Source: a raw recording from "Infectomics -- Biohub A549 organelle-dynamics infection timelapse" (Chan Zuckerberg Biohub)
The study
The archive images live A549 human lung adenocarcinoma cells carrying a fluorescent organelle reporter, in 3D over time, on a combined label-free and light-sheet microscope (Mantis), uninfected or infected with Zika or dengue virus. With this marker, 12 uninfected and 12 dengue fields are listed.

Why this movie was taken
It is one of many fields collected to follow organelles during infection, not chosen for any event. Cells received dengue virus at MOI 5. Top panel: fluorescence, green = TOMM20 (mitochondria), magenta = mCherry viral infection sensor. From general knowledge, not the record, such sensors are anchored in the endoplasmic reticulum and move into the nucleus once the viral protease cuts them. Bottom panel: label-free phase of the same field, a single plane. 50 frames, 28 min apart, from 4.5 to 27.37 h after infection (taking the archive's 'hours post perturbation' as the first frame); 0.189 µm per pixel. Fluorescence is a projection that may miss part of the cell depth, shown with gamma 0.7 and fixed contrast; the brightest parts can saturate. Bleaching, drift and focus are uncorrected. Fields of one well may overlap.

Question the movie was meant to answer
Do the sensor's location, the mitochondria and the cells' appearance change over this period, and if so when and in which cells?

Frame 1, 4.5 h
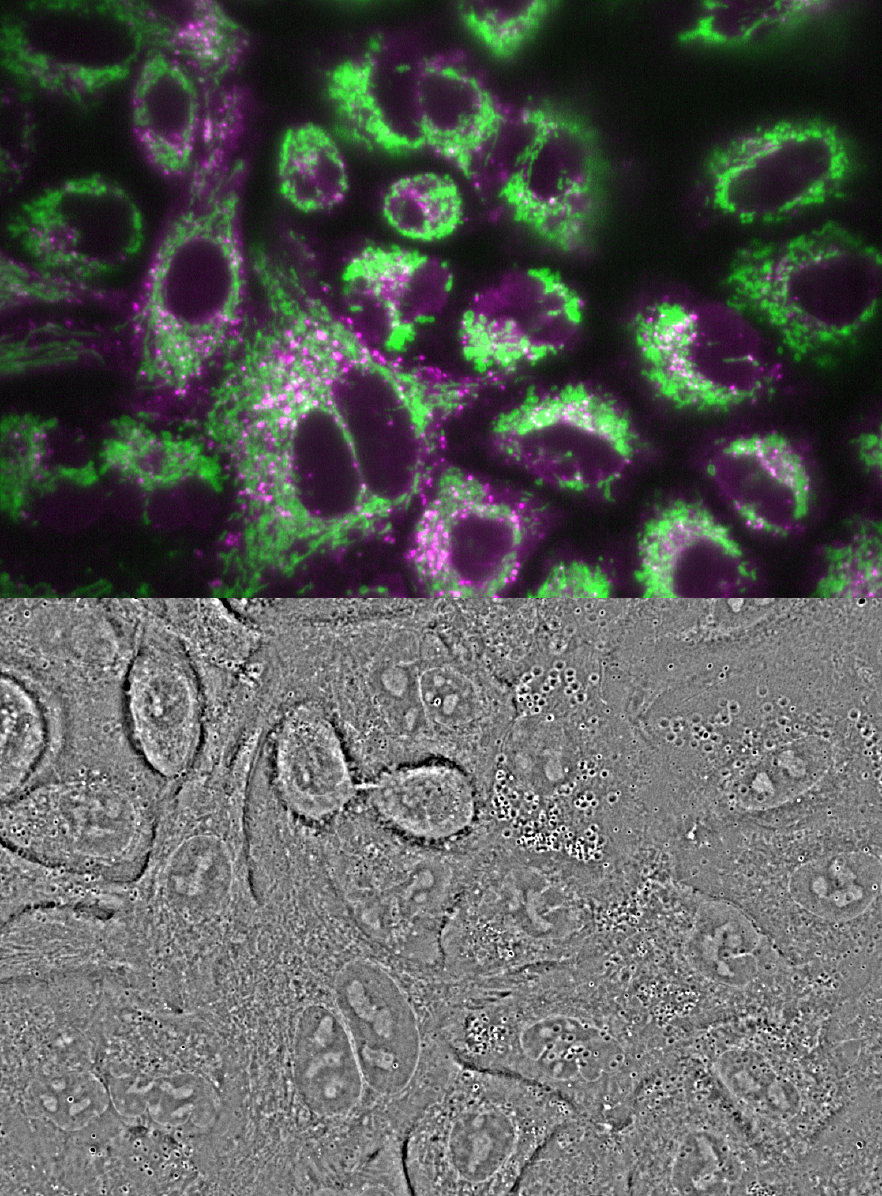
These A549 lung carcinoma cells have received dengue virus, whose RNA is translated at the endoplasmic reticulum into a polyprotein that the viral NS2B-NS3 protease helps cut. The sensor should stay on ER membranes until that protease releases its mCherry to enter the nucleus, so nuclear mCherry would report active viral translation. TOMM20, in the outer mitochondrial membrane, shows whether the mitochondrial network, which fuses, divides and travels on microtubules, is remodelled; in other work dengue proteins alter both fusion and fission.

At 4.5 h most cells still look uncommitted. Nuclei exclude mCherry or hold only a faint haze, while the sensor sits in cytoplasmic puncta, brightest in the large cell with two closely apposed nuclei and its neighbour below. These puncta are not a smooth ER pattern; they are probably sensor clustered in membranes or mCherry accumulated in lysosomes. Several cells toward the middle carry a haze over the nuclear region, too weak to call cleavage. Mitochondria already differ between cells, from spread threads to dense clumps beside the nucleus, so clumping alone cannot be read as infection. Nucleoli are distinct, some cells hold clusters of round refractile bodies, probably lipid droplets or vacuoles, and two rounded cells joined by a thin bridge are probably daughters finishing cytokinesis.

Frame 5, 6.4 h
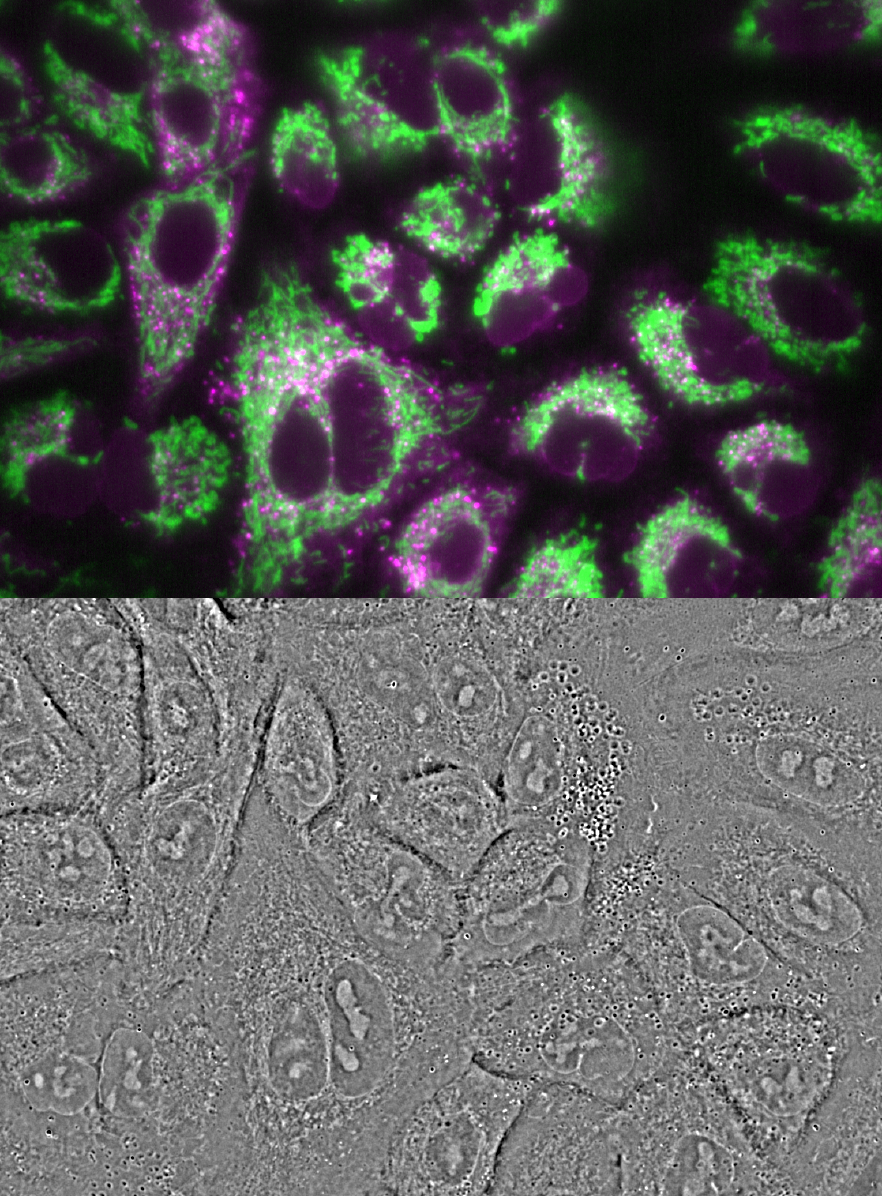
The two daughters are completing their return to interphase. The bridge between them persists to about 5.4 h and can no longer be made out by 5.9 h, probably because abscission finished, while both cells flatten and their nuclei and nucleoli become distinct. One daughter's mitochondria shift from a ring into a mass beside its nucleus, as expected when microtubules reorganise after division.

Other cells also redistribute mitochondria. The cell beside the refractile cluster and the nearby cell with a lobed nucleus both gather them into a one-sided crescent. Motor transport, nuclear movement or early infection could each do this, so it is not yet a viral sign.

In the lobed cell, weak mCherry haze fills the nucleus and its bulge, but similar haze was present at 4.5 h; no nucleus clearly gains sensor. The cell with two apposed nuclei loses some bright puncta on one flank and keeps threadlike mitochondria, perhaps through membrane traffic, bleaching or a depth change. Convincing protease activity is not yet visible.

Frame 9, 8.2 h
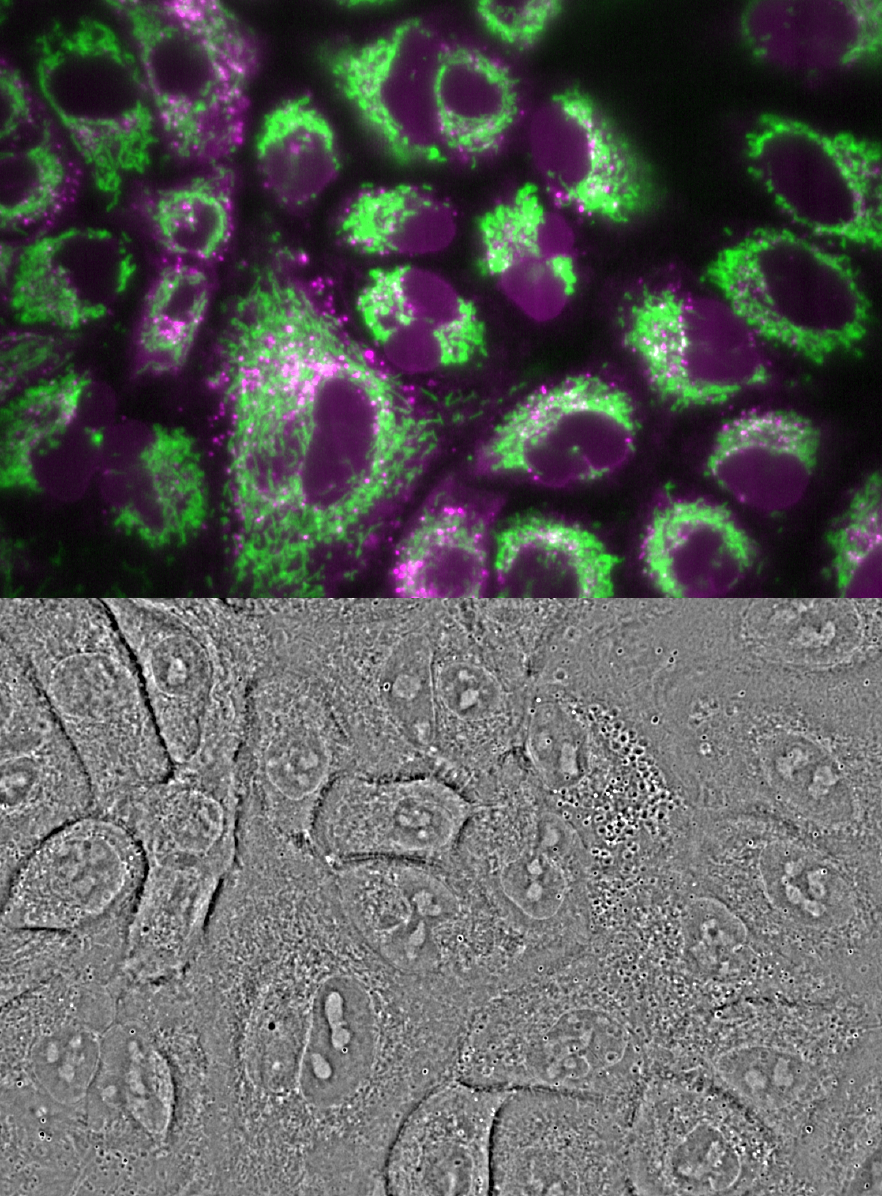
The elongated cell with spread, threadlike mitochondria has divided, so it was still cycling despite the virus. It is flat at 6.8 h, a sphere with its mitochondria around a dark centre at 7.3 h, and two daughters at 7.8 h that are already spreading by 8.2 h. Its mitochondria and sensor puncta go to both daughters, and their nuclei stay dark, so there is no sign of released mCherry there.

By contrast, nuclear mCherry rises modestly but steadily in several central cells, most clearly in the lobed cell and its compact neighbours, while nuclei toward the right remain dim. This could be early protease cleavage, but mitochondria also withdraw from over these nuclei, and rounder nuclei hold more signal in projection, so it remains tentative. The lobed cell's mitochondria now clump on one side and in the notch between its lobes.

In the large binucleate cell, threadlike mitochondria spread over one nucleus. Phase still shows both nuclei, so none was lost.

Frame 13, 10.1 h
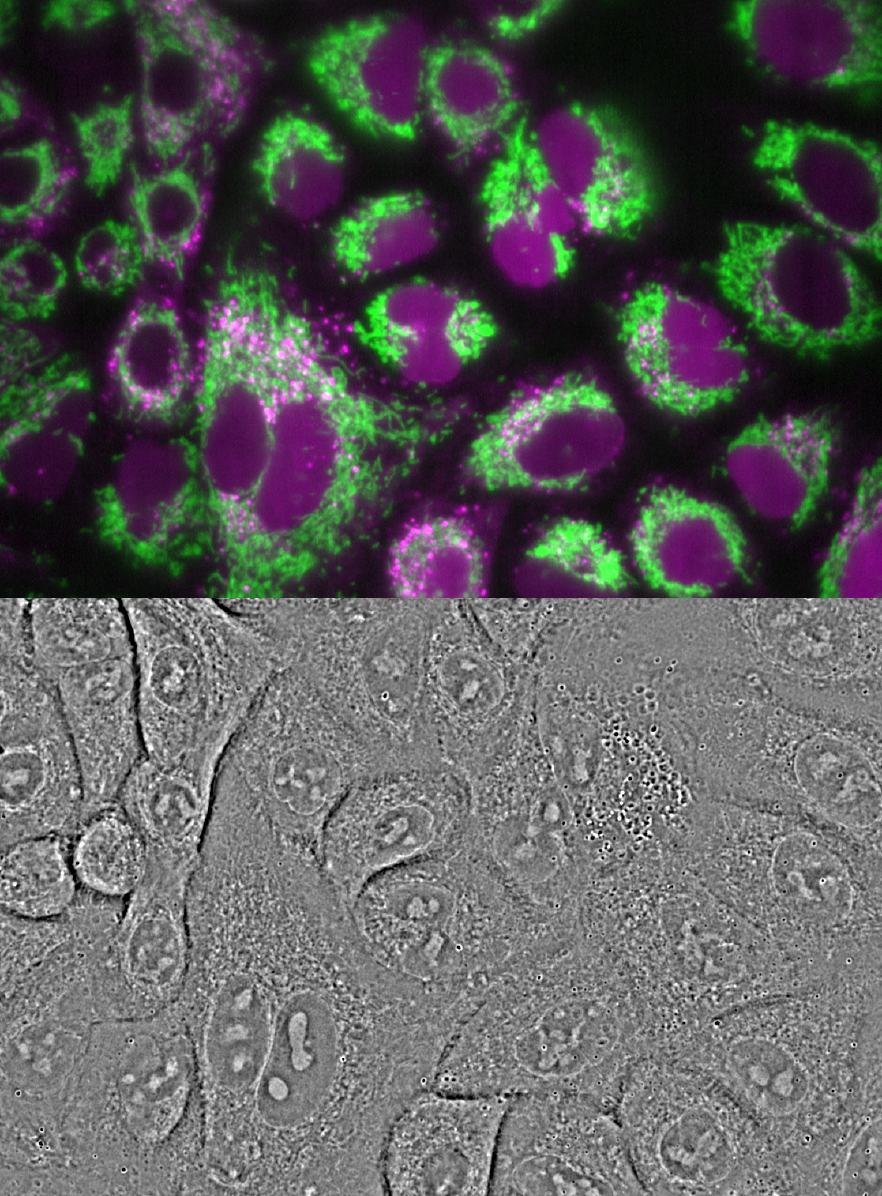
Sensor release into nuclei now looks more convincing and reaches more cells, as expected if viral protease is accumulating. Nuclear mCherry climbs gradually from 8.7 h in the lobed cell, its central neighbours and the cell beside the refractile cluster, and several nuclei farther right, dim before, now follow. In the binucleate cell, one nucleus was already clear of mitochondria at 8.2 h and still brightens, so mitochondrial withdrawal cannot explain all the gain. Its second nucleus is uncovered by 9.6 h and reaches similar brightness, as expected for two nuclei sharing one cytoplasm. Rising sensor expression remains possible, and cytoplasmic puncta persist, so any cleavage is incomplete.

Cells on the left keep dark nuclei and keep cycling. One rounds at 8.7 h and is two daughters at 9.2 h; another rounds by 9.2–9.6 h and has divided by 10.1 h. These cells probably lag in infection or escaped it. Mitochondria stay threadlike in the binucleate cell but clumped in the lobed one, so sensor release does not yet track one mitochondrial shape.

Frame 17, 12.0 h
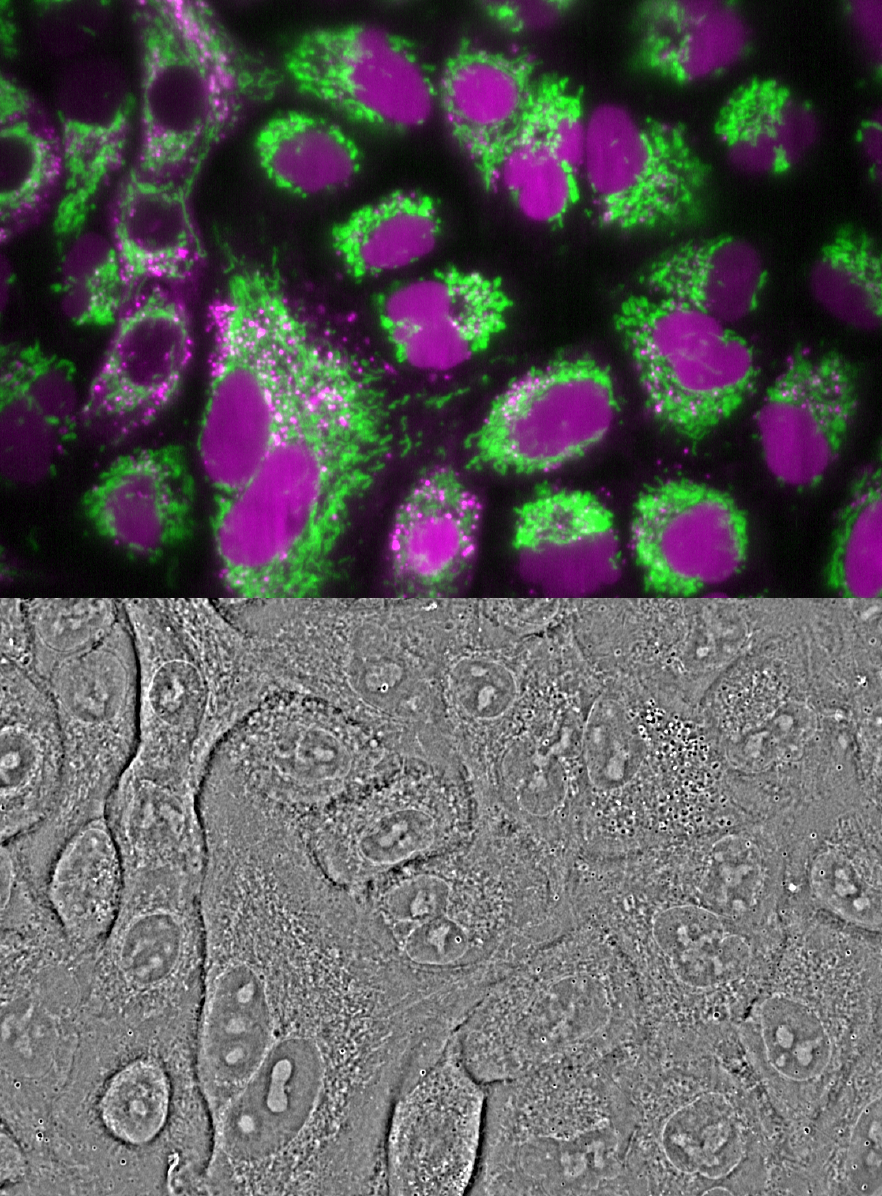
Viral protease activity probably keeps building, because released mCherry accumulates further in nuclei across the centre and right. The binucleate cell's two nuclei brighten together, and the oval cell to its right goes from dim to bright without its mitochondria moving away, so uncovering cannot explain the gain. The puncta-rich cell between them at the lower edge follows. Rising sensor expression could add to this, but several left-hand nuclei stay dark.

Two cells with dimmer nuclear signal at the right still divide: one is a sphere at 10.6 h and two daughters by 11.0 h, the other rounds at 11.0 h, trailing retraction fibres, and has divided by 11.5 h. So division is not confined to dark-nucleus cells. The first pair's nuclei look dark at 11.0 h and hold mCherry again by 11.5 h, as expected if soluble sensor disperses at nuclear envelope breakdown and is reimported.

Mitochondria remain threadlike in the binucleate cell despite its bright nuclei, so sensor release still precedes any obvious network collapse there.

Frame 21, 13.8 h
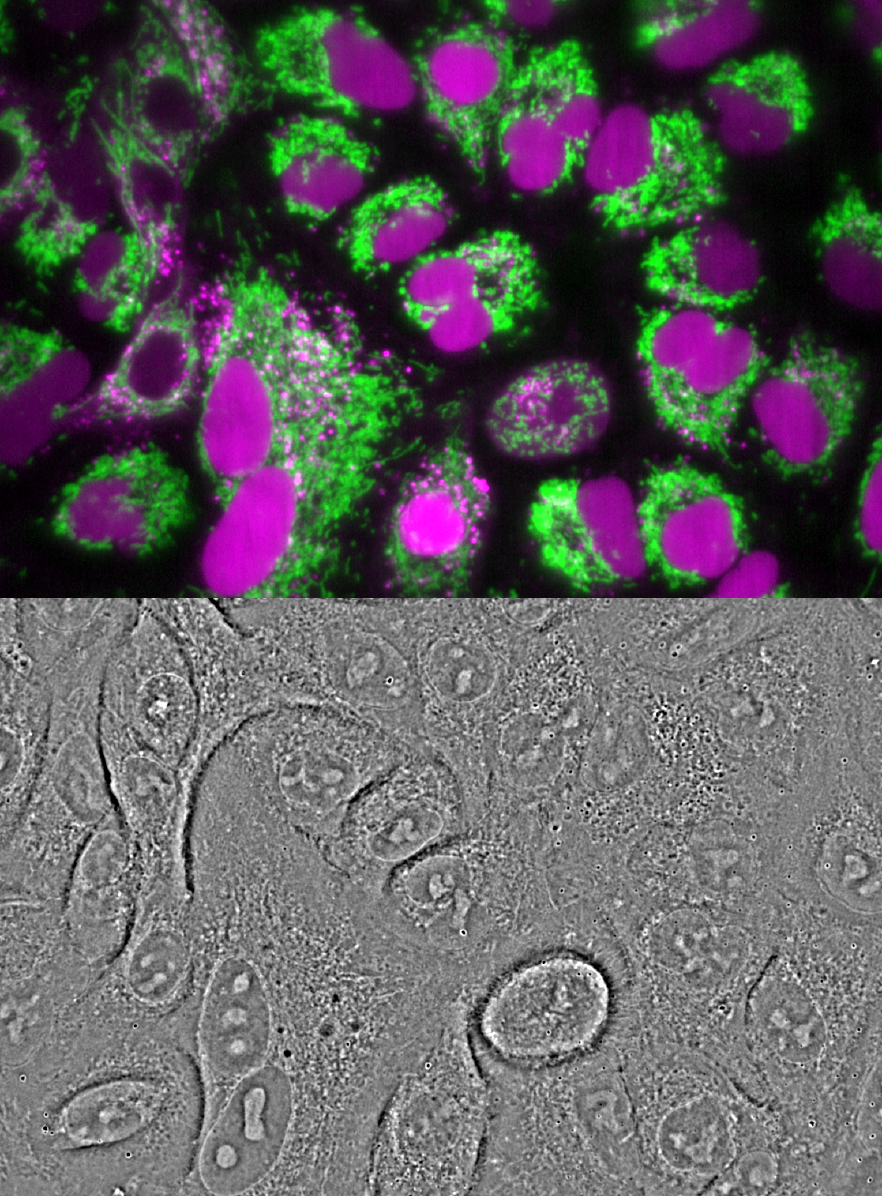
The oval cell to the right of the binucleate cell has probably entered mitosis, even though its bright nuclear sensor suggests active viral protease. At 13.4 h it is flat, with a large mCherry-filled nucleus ringed by mitochondria. By 13.8 h it has rounded and bears fine retraction fibres, the mCherry has spread through the whole cell, and mitochondria and puncta surround a darker centre where chromosomes probably lie. Such dispersal within one frame interval fits nuclear envelope breakdown and supports the earlier idea that released sensor is soluble. Its weaker TOMM20 may partly reflect a taller cell extending beyond the imaged depth. Early death could also round a cell, so seeing daughters would settle this.

Elsewhere nuclear mCherry keeps building, most strongly in the puncta-rich cell at the lower edge and also in the binucleate cell, whose mitochondria remain threadlike. Several left-hand nuclei still exclude it, so the difference between cells persists.

Mitochondria reorganise in one bright cell, the compact one above the oval cell with a two-lobed nucleus. At 12.4–13.4 h those on its larger side ring a TOMM20-poor zone set against the nuclear notch, as if another compartment, perhaps centrosome and Golgi or virus-modified ER, were excluding them. The lobed cell keeps its one-sided clump.

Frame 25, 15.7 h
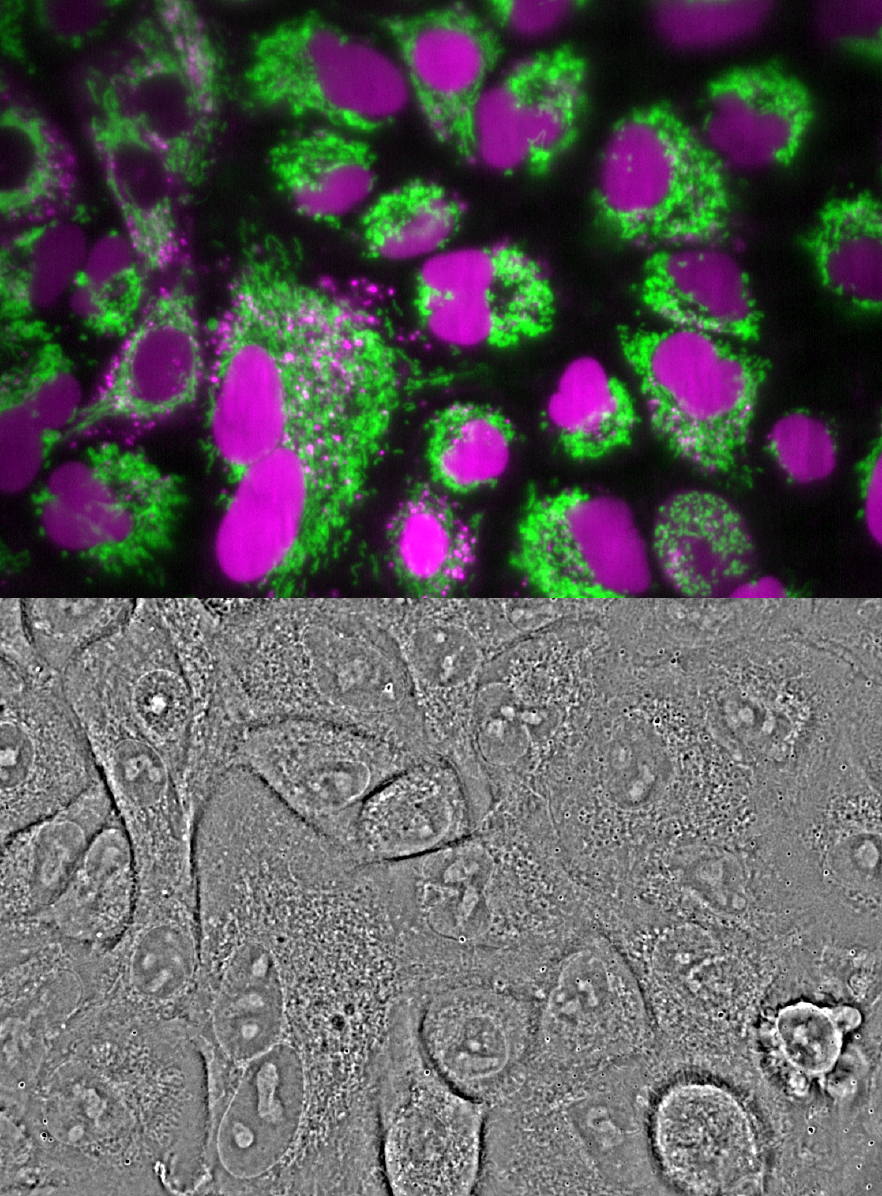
The oval cell was in mitosis, not dying: by 14.3 h it is two round daughters, and by 14.8 h mCherry is concentrating in both nuclei and brightens further by 15.2 h as the cells flatten. So released sensor is reimported once envelopes re-form, and a cell with probable protease activity can still divide. A second bright-nucleus cell, at the lower right, is round by 15.7 h with its mCherry dispersed and a dark centre, probably also mitosis.

The first clear death is its right-hand neighbour. Still flat with a bright nucleus at 15.2 h, by 15.7 h it has shrunk and blebbed, as in apoptosis. Its mCherry is compacted and TOMM20 is almost undetectable, through loss or because the cell lifted out of depth. Viral stress is a plausible cause, but one death cannot show it. The puncta-rich cell at the lower edge contracts and its nucleus shrinks while holding mCherry, perhaps early dying.

Two sisters now differ. The cell left of the binucleate one, the lower daughter of the 7.3–7.8 h division, gains nuclear sensor, while the upper daughter stays dark, so a shared mother does not fix when the sensor is released. The binucleate cell forms its first small vacuoles, clearest at 14.3–15.2 h.

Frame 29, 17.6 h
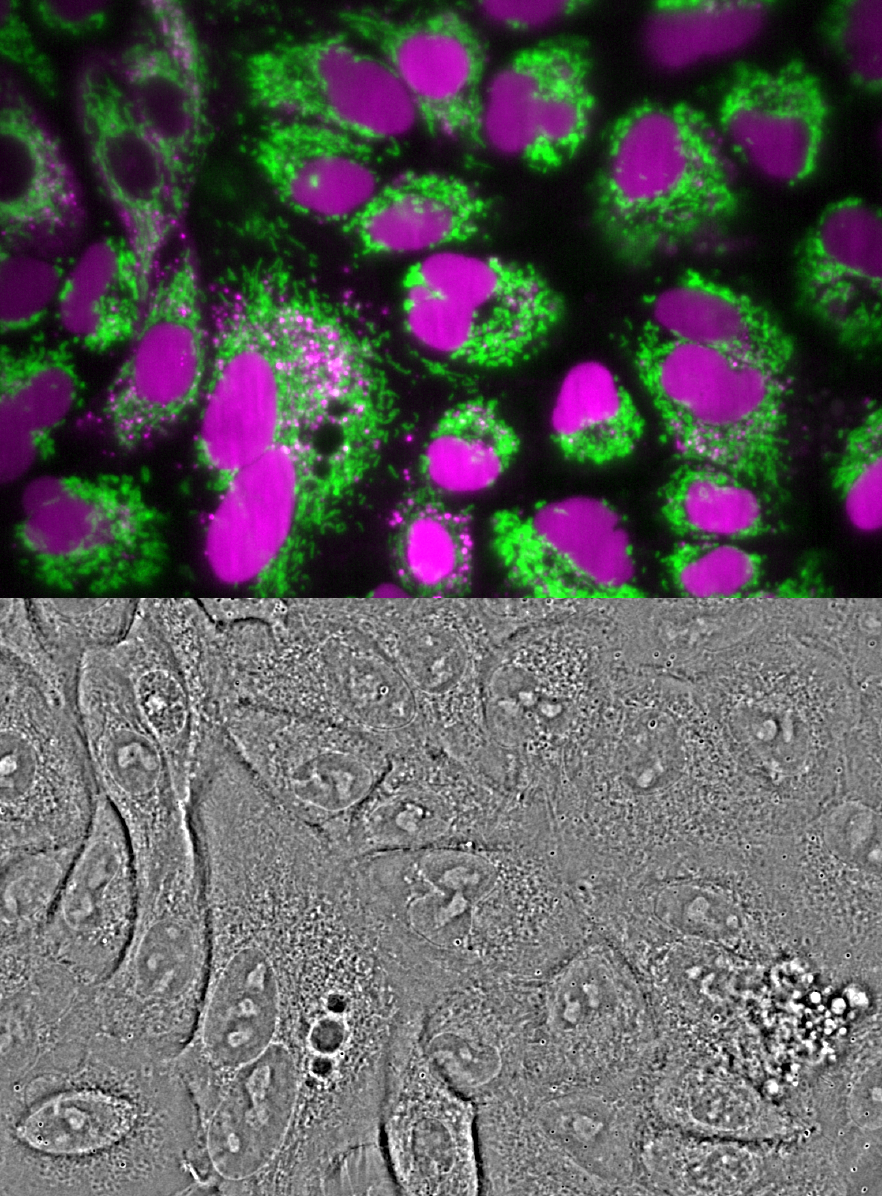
The flat cell at the lower right did divide: two round daughters are present by 16.2 h, their mCherry concentrates in the nuclei by 16.6 h, and both have flattened by 17.6 h. This is another division despite probable protease activity. Its dying neighbour breaks into a cluster of refractile bodies by 16.2 h, as in late apoptosis. Its compact mCherry disappears at the same step, probably leaking out or leaving the imaged depth, while faint TOMM20 and sensor puncta linger briefly.

The binucleate cell now vacuolates strongly. After its first few vacuoles dwindled, new bodies beside its nuclei enlarge from 16.2 h into a row of large vacuoles by 17.1–17.6 h, excluding both TOMM20 and mCherry. Swollen endosomes or lysosomes, macropinosomes or dilated ER are all possible. Its mitochondria stay extended around them, so the change is local so far.

The cell to its left more than doubles its nuclear mCherry, while its sister from the 7.3–7.8 h division stays dark. Viral components may have been shared unequally, or the two may have been infected or restrained differently afterwards. The puncta-rich cell at the lower edge stays compact but intact, so its predicted death has not followed.

